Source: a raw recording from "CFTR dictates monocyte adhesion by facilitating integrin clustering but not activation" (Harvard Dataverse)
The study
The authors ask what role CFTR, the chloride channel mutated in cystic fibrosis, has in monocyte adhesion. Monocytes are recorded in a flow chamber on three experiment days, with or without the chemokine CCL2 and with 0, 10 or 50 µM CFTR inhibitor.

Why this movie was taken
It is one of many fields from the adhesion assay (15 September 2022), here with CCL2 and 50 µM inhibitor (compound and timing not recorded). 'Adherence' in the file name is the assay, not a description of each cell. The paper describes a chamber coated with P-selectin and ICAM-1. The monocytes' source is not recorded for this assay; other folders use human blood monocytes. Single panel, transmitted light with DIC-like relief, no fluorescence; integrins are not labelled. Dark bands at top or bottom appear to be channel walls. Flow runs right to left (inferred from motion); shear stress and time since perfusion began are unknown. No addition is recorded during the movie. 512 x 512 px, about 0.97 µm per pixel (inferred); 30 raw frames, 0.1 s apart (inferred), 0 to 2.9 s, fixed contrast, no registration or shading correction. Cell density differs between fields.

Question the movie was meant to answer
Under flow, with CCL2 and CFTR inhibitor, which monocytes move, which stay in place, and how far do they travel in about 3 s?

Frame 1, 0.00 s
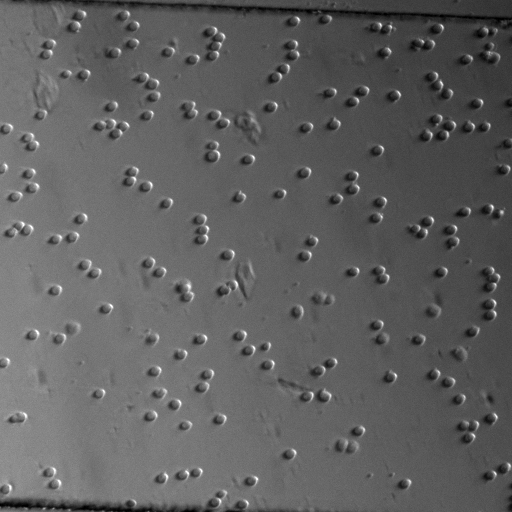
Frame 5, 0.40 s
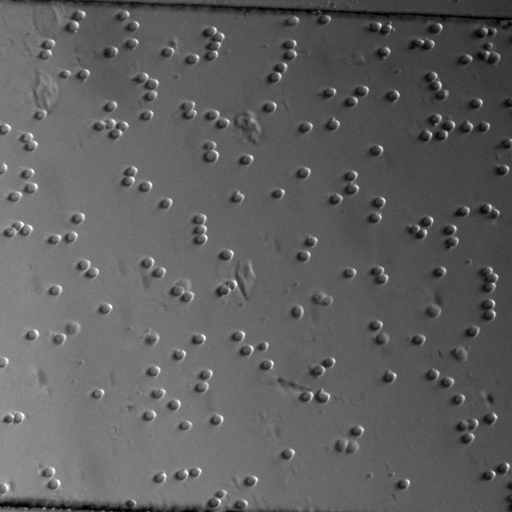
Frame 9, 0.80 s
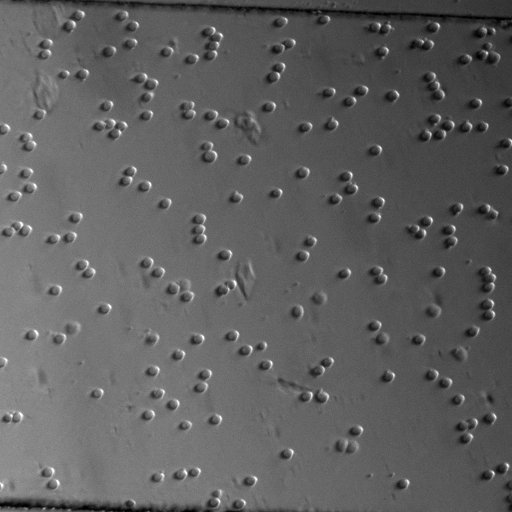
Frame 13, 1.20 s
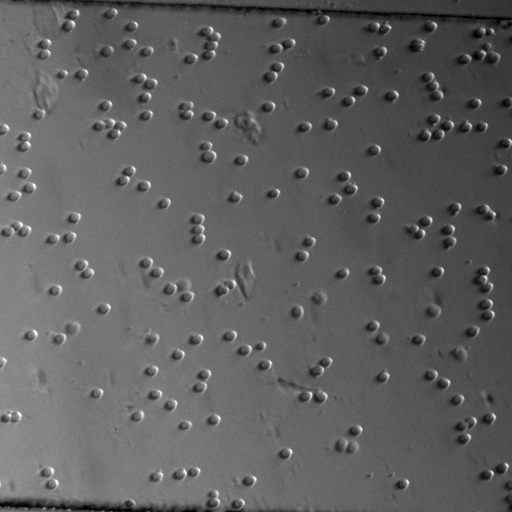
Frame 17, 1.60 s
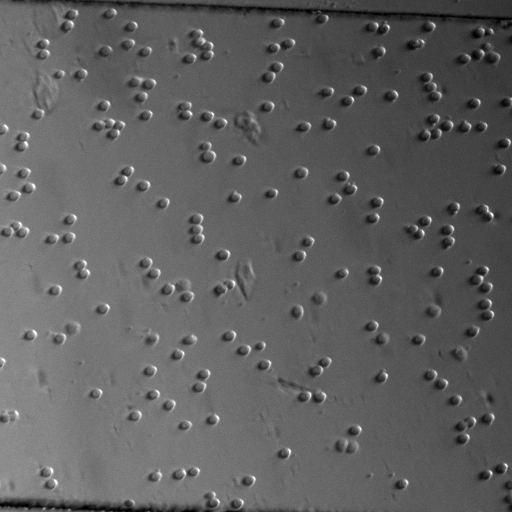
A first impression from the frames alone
Still monocytes and large slips sit on opposite sides of one channel. Seen (tracking in the notes): sixteen of about 17 cells that moved less than 0.5 µm lie in the lower half, while the largest slips and the 33 µm traveller lie near the upper wall. Established: in a rectangular channel, wall shear is roughly symmetric about the midline and falls near both side walls, so laminar flow alone should not favour slipping near one wall. Inference: P-selectin, ICAM-1 or CCL2 coating, channel height or residence time may vary across the width. If so, where a field sits could mimic or hide an effect of CFTR block.

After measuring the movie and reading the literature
Stuck cells cluster locally; no channel-wide side effect
In this 3-second film about 13 cells that never move all sit in the lower half of the channel, but most of those that an overlapping film can show are stuck at the same spots there too, rolling cells beside them are not slowed, and another stretch favours the opposite side.

What could not be tested comes first: no ligand, bead or reversed-flow data exist here, and the paper could not be opened. The cause of the pattern is therefore unknown.

Monocytes rolling on P-selectin and ICAM-1 creep downstream, and some arrest. The first reader saw arrested cells on one side of the channel and the largest slips on the other, and suspected a gradient across the width.

The first half stands. Of full-length tracks, 0 of 92 in the upper half and 14 of 69 in the lower moved under 0.5 µm; one of the 14 is debris. Wall tilt, threshold and drift do not produce it. The frames are raw and unprojected, but a 3-second excerpt cannot tell a long pause from permanent arrest, and 30 to 40 px grouping makes the p value too strong. The second half is weaker. The 33 µm traveller is real, and 10 of the 17 largest displacements lie in the top quarter, but mover medians are 8.2 and 7.6 µm (p=0.97).

The interpretation fails for this field. A gradient in stickiness or shear should also slow the rolling cells. It does not: movers within 40 px of a still cell travel 7.0 µm against 7.4 µm elsewhere (19 and 124 cells, p=0.80). The still objects are a separate class, 11 of 14 unusually blurred, several broad and flat. Spread cells would look so; cells on another plane might too.

Field 3 proved to image much the same stretch, shifted 143 px. Of 10 still cells in shared view, 8 match a still cell there within 4 px, against 2 of 108 rolling cells. One was truly absent. Most were thus stuck in both recordings, and field 3 is no independent repeat. Outside the shared view field 3 shows no bias (6 of 46 and 4 of 33), field 6 reverses it (48 upper, 23 lower), and three further fields show none, two of them with few stills. This meets the reader's own refutation.

Against me: large slips lean to the upper side in 5 of 6 movies, significantly in two (field 6, p=0.02; NA 50 µM field 3, p=0.002), pooled odds ratio 1.46, p=0.02, though 1.20 (p=0.32) in CCL2 fields alone. Mild unevenness of flow stays open; it would not explain the still cells.

The best account, about 80%, is patchy, long-lived arrest sampled twice. Whether the patch held more ligand or gathered cells by chance is untested. Sudden slips of rolling leukocytes are known (PMC4928115). What remains is a caution about two files: fields 3 and 8 share stuck cells and should not count as separate samples. Whether the authors handled this is unknown.

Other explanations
1. P-selectin, ICAM-1 or CCL2 graded across the whole width. Against: rolling cells not slowed on the still side or near stills; reversed in field 6. About 5%. A local coating patch is a version of the best explanation and is not excluded.

2. Flow or shear uneven across the width. Against, in this field: displacement against y rho -0.06, p=0.47. FOR: NA50 field 3 has faster upper movers (10.2 against 7.8 µm, p=0.0017; >=12 µm in 15 of 45 and 5 of 62, p=0.002); field 6 has more >=12 µm movers above (13 of 40 and 7 of 59, p=0.02); here 10 of the top 17 are in the top quarter; 5 of 6 movies lean upper; pooled OR 1.46, p=0.02. It weakens without NA50 field 3 (1.25, p=0.20) and in CCL2 fields alone (1.20, p=0.32). Mild unevenness of flow is therefore open, but it would not explain the stills. About 7%.

3. Blurred stills are on the ceiling or are debris. FOR: blur; a rolling cell clears one without stopping; one 'still' is debris. Against: 7 stills with sharpness >=10.7 are all lower, 0 upper. Possible for some objects; about 8% as the main account.

4. Tracking, tilt or drift: excluded by checks.

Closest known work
Nearest opened: PMC4928115 (passages): neutrophils rolling on P-selectin make forward microjumps when a tether breaks. Same kind of sudden slip; differs in cell type and chamber, and the passages read compare no sides of a channel.

PMC13685610 (passages): later work on integrin clustering in monocytes that cites the CF-monocyte result as its own previous study. Same theme of arrest; the passages returned describe no map across a flow channel.

PMC3281875 (abstract only in search, a check, not opened): local flow around adherent cells and cell-cell interactions; tumour cells and side-view PIV.

No paper reporting this asymmetry was found. What is left as new is small: two files of this archive overlap and share stuck cells.

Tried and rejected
A template averaged over all detections was smeared and rejected, then rebuilt from isolated cells. Full tracks limited to 4.5 px per step missed the biggest jump, so stitched tracks were added; these were not hand-curated and may mislink crowded cells. Overlap of the other fields was first judged by debris correlation, which is weak for the streak feature (0.61-0.74 everywhere); it was replaced by the still-constellation search, which finds the known overlap (shifts within 80 px vertically and 420 px horizontally). NA 50 µM field 3 shows similar marks, rotated about 3 degrees (0.70-0.77): same channel or repeated moulded marks, unresolved. No effect of the CFTR inhibitor was tested; too few independent fields.

